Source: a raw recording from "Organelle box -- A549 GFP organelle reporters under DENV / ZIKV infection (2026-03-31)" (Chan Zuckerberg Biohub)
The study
Live A549 human lung adenocarcinoma cells, each well carrying one GFP-tagged organelle marker, were imaged in 3D every 6 h on a spinning-disk confocal, either uninfected (two replicate wells) or infected with dengue or Zika virus.

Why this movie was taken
It is one of many fields collected to follow organelles over time with and without infection; nobody chose it for what it shows, so it may be uneventful. This field is an uninfected control, well B5. Left panel: GFP-tagged CLTA, a marker for clathrin-coated vesicles, as a maximum projection that may not span the cells' whole depth (grey, gamma 0.7; the brightest parts can saturate). Right panel: label-free phase of the same field, one plane, reconstructed from brightfield. Scale 0.352 µm per pixel; each panel is about 210 µm wide. There are only 4 frames, at 0, 6, 12 and 18 h after the first, so cells can move, divide or detach unseen between frames. Contrast is fixed across movies of this marker; bleaching, drift and focus are not corrected. The archive's machine-predicted nucleus and membrane channels are not shown.

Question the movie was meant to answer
Without virus, do the distribution and brightness of the CLTA signal, and the number, shape and arrangement of the cells, change over 18 h, and if so how?

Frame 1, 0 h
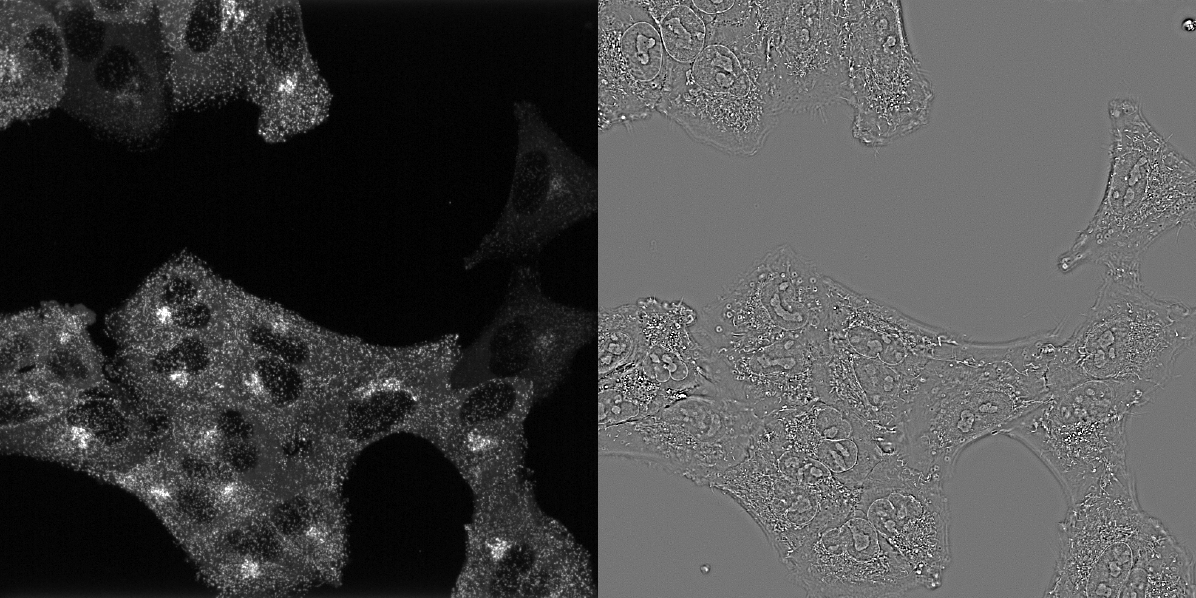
These A549 cells are running clathrin traffic at two main sites. Clathrin light chain A binds heavy chains to form triskelia, which assemble into coats, bud vesicles and then return to the cytosol. In other cells, plasma-membrane pits usually form and uncoat within a minute or so, while coats at the trans-Golgi network and endosomes sort cargo such as lysosomal enzymes. Dengue and Zika commonly enter by clathrin-mediated endocytosis (PMC2592694, PMC7069030), so this uninfected well provides the baseline; at 6 h intervals it can report the steady-state distribution of coats, not individual budding events.

At 0 h the CLTA pattern looks healthy. Fine puncta cover the cells out to their free margins, as expected of coated pits and vesicles, and most cells also hold a dense cluster beside the nucleus, probably trans-Golgi and recycling-endosome coats. The haze between puncta is probably unassembled clathrin, which the nuclei exclude; dots over nuclei likely lie on membrane above or below them, merged by projection. A few cells, including two at the right, are much dimmer, about a third of the level of their neighbours, probably from lower tagged-CLTA expression.

The cells form spread, subconfluent epithelial islands joined by narrow bridges, covering about half the field and leaving open substrate to move into. Phase shows roughly 26 nuclei with prominent nucleoli and no clearly rounded mitotic cell. At least five nuclei are notched or lobed, including a three-lobed one at the left edge; irregular nuclei are common in cancer cells, so here they are part of the starting state.

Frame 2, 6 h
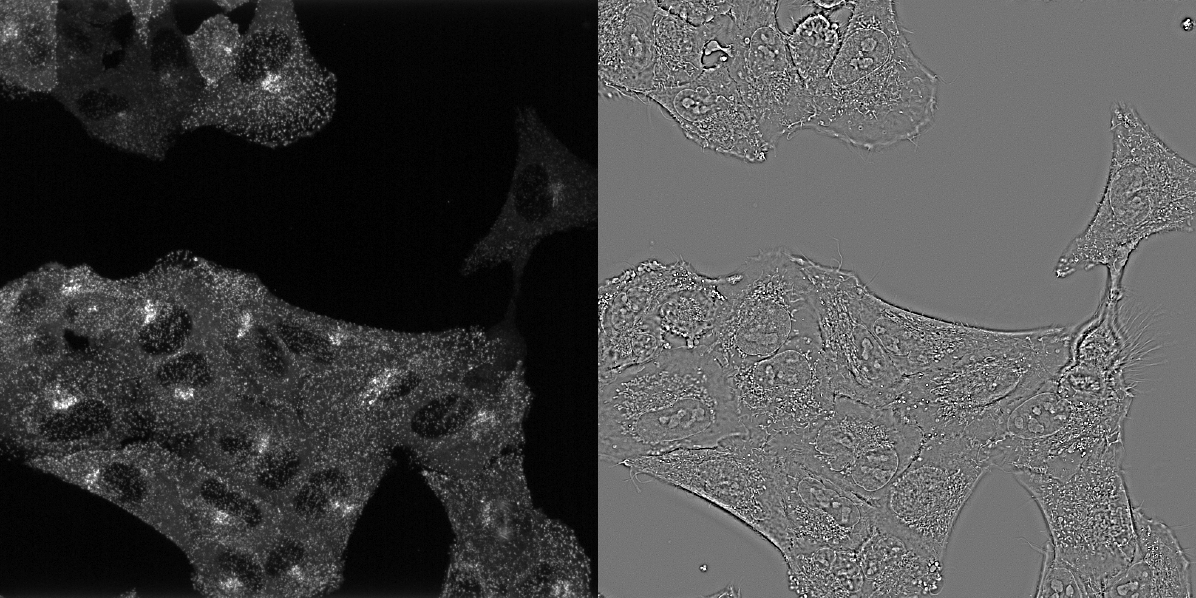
The cells rearranged over these 6 h while clathrin traffic kept its layout. At the left of the main island, neighbours have spread into the cleft that separated them and joined into a nearly continuous margin, with only a small hole left, probably through lamellipodial crawling and new cadherin contacts. At the crest of that margin, CLTA puncta lie in short radial rows with little cytosolic haze between them, as expected of coats on a very thin lamella.

The dim lower cell of the right-hand pair did the opposite: it drew in from about 50 µm across to a body of about 15 µm, leaving fine hair-like processes on the substrate. These are probably retraction fibres; contractile withdrawal or early mitotic rounding could both produce them. No juxtanuclear CLTA cluster stands out in the exposed part of its body, unlike at 0 h. A compact lens-shaped mass at its base could be a squeezed nucleus or condensing chromosomes, and phase cannot tell which. In the upper island, small gaps have opened between cells; one cell beside them is now compact while its neighbour spreads a broad, puncta-rich front.

Most other cells retain a juxtanuclear CLTA cluster, some looser or repositioned around the nucleus, so sorting compartments appear to move with the cells rather than disperse. Average CLTA signal per covered area is about 10% lower than at 0 h, in puncta as well as overall, with puncta equally dense; bleaching or thinner spread cells could explain that without a change in traffic.

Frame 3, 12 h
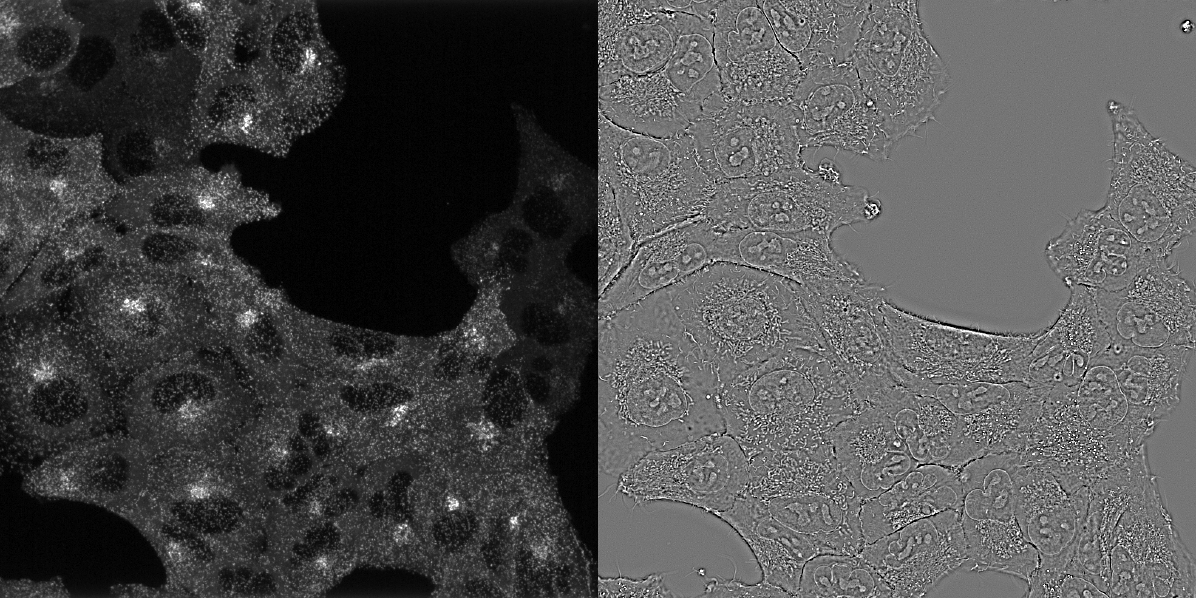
The two islands have fused on the left: cells crossed a gap that had been about 35 to 65 µm wide and now adjoin along most of it, leaving a bay to the right. Lower down, the cleft between the main island and its right-hand arm has largely filled, and cells have entered along the rim of the lower-left gap. Cell cover rose from about 54% to 72% of the field, the largest step so far. Crawling and spreading probably did most of this, with help from proliferation and cells entering from outside the field.

Division is possible at the right, where the two dim cells have become a group with about four nuclei sharing their low CLTA level. Shared dimness fits the mitotic reading of the narrow, fibre-anchored cell at 6 h, but one division would give only three nuclei. A second division or the arrival of another dim cell is needed too, and no mitosis was caught.

In the crowded lower centre, what look like small paired nuclei are mostly the two or three lobes of single nuclei: phase borders enclose each group in one cell, usually with one CLTA cluster. They are therefore weak evidence for recent daughters; lobed nuclei were already present at 0 h.

Clathrin organisation persists through the crowding: most well-labelled cells keep surface puncta and a compact juxtanuclear cluster, including those in the new bridge. Dim cells border bright ones sharply, so brightness differences still look cell-intrinsic.

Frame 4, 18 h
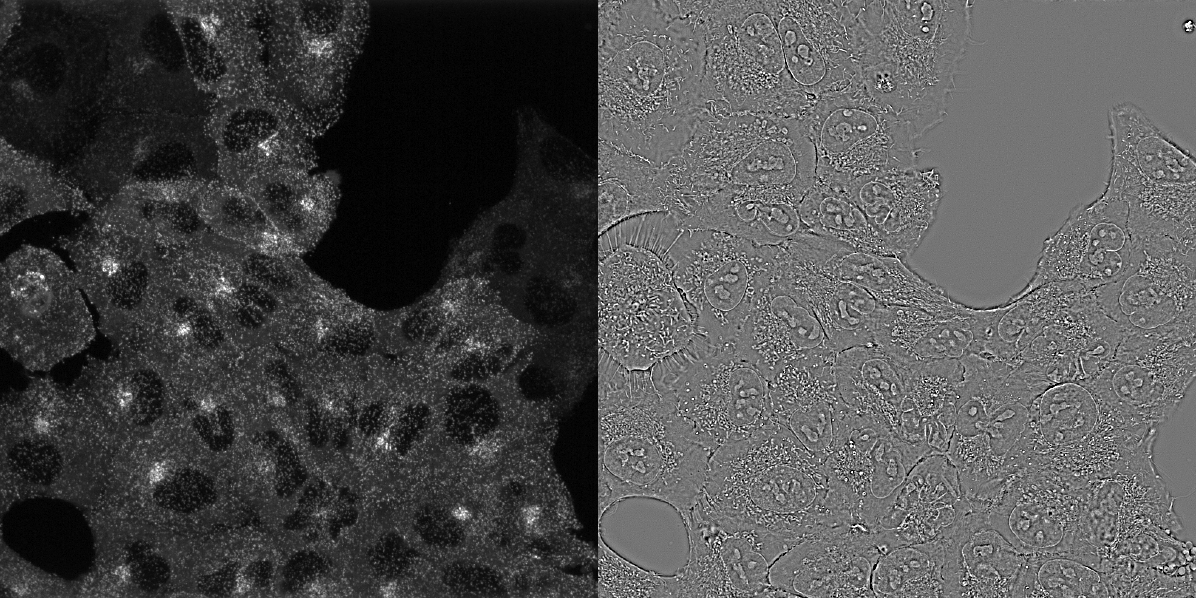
The sheet kept closing while one cell at its left margin pulled away from its neighbours. The bay's lower edge advanced about 10 µm and its upper notch sealed; the lower-left gap shrank to a smooth-rimmed oval hole about 30 µm across, and a small gap at the bottom closed. Crawling probably drives this, perhaps with an actomyosin cable around the hole.

The withdrawn cell has a rounded outline, with retraction fibres bridging the new cleft. Its CLTA forms a ring of coarse bright spots beside a faint hazy patch, without a clear dark nucleus. Early mitosis would fit: in dividing human cells CLTA leaves its interphase Golgi pattern and concentrates on the spindle (PMC2994903). However, the cell is still about 44 µm long, with part of it beyond the field edge, and shows no clear chromosomes, so stress or contraction remains possible.

Elsewhere, puncta and compact juxtanuclear clusters persist, and the right-hand group remains dim with about four nuclei. Several nuclei are notched or lobed, as some were at the start. Over 18 h, this uninfected sheet became fuller and more continuous: nuclei rose from roughly 26 to 41 and cell cover from about 50% to 80% of the field, so average packing hardly changed.

CLTA layout stayed the same, but the signal per covered area fell by about 15 to 20%. Puncta kept nearly the same density while growing fainter. Other uninfected fields in this well and in the replicate well dim by a similar amount, so bleaching, or cells thinning or changing expression with time, is likelier than a local event.

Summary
Clathrin light chain A joins heavy chains in triskelia that coat budding vesicles and are then recycled. From 0 to 18 h these A549 cells kept this traffic in one layout: fine puncta out to the cell margins, probably surface pits and vesicles, and a dense cluster beside most nuclei, probably trans-Golgi and endosomal coats. The signal in that layout faded modestly. The cells around this machinery reorganised. At 0 h they formed separate islands. By 6 h neighbours had closed a cleft on the left, and a dim cell on the right had narrowed, leaving probable retraction fibres. By 12 h the islands had fused on the left, and the dim group held about four nuclei, so division is possible. By 18 h the bay and lower-left hole had shrunk, while one left-margin cell had rounded in outline and withdrawn, with an altered CLTA pattern. Crawling, spreading, proliferation and immigration could all have contributed; 6 h sampling cannot separate them.

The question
Largely answered for this field. Cell number and arrangement clearly changed: nuclei counted by eye rose from roughly 26 to 41 between 0 and 18 h, and cell cover rose at every step, from about 50% to 54, 72 and 80% of the field, turning separate islands into a nearly continuous sheet. Nuclei and cover rose together, so average packing hardly changed. Some cells became compact and others spread; lobed nuclei were present from 0 h. The CLTA distribution was broadly stable: puncta per area fell less than 10%, and clusters stayed about four to five times brighter than the typical cell area. The withdrawn cell at 18 h is the clear exception. Brightness differed strongly between cells, and the field as a whole lost about 15 to 20% of its signal per covered area. Three other uninfected fields, from both wells, lost about 13 to 18%, so the fall is not peculiar to these cells. Bleaching, thinner spread cells or lower expression could each cause it. Coat dynamics and division rates remain unmeasured.

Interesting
1. The right-hand cells stay at roughly a third of their neighbours' CLTA level as their nuclei increase from two (0 h) to about four (12 and 18 h); one division would give only three. Heritable low tagged-CLTA expression, such as partial silencing, could explain this. Confidence is high for persistent dimness and low for shared lineage. Track nuclei every 10 min, then sort dim and bright cells and measure tagged and total CLTA and transferrin uptake.

2. The withdrawn cell at 18 h gathers CLTA into coarse spots around a hazy patch. This could be mitotic clathrin and Golgi reorganisation, or stress. Confidence is high for the altered pattern and low for its cause. Image DNA, tubulin, a Golgi marker and a death dye through the event.

3. Notched and lobed nuclei are already present at 0 h, when half the field is open, and petal-like ones are conspicuous in the crowded centre at 12 and 18 h. Crowding and imaging during the movie therefore cannot be the only causes. Actomyosin force on the nucleus, which deforms nuclei in other cancer cells (PMC5527285), or earlier faulty mitosis could produce them; overlapping nuclei could mimic some. Confidence is high for the shape and low for the cause. Compare lamin and DNA stacks across densities, with and without a myosin inhibitor.

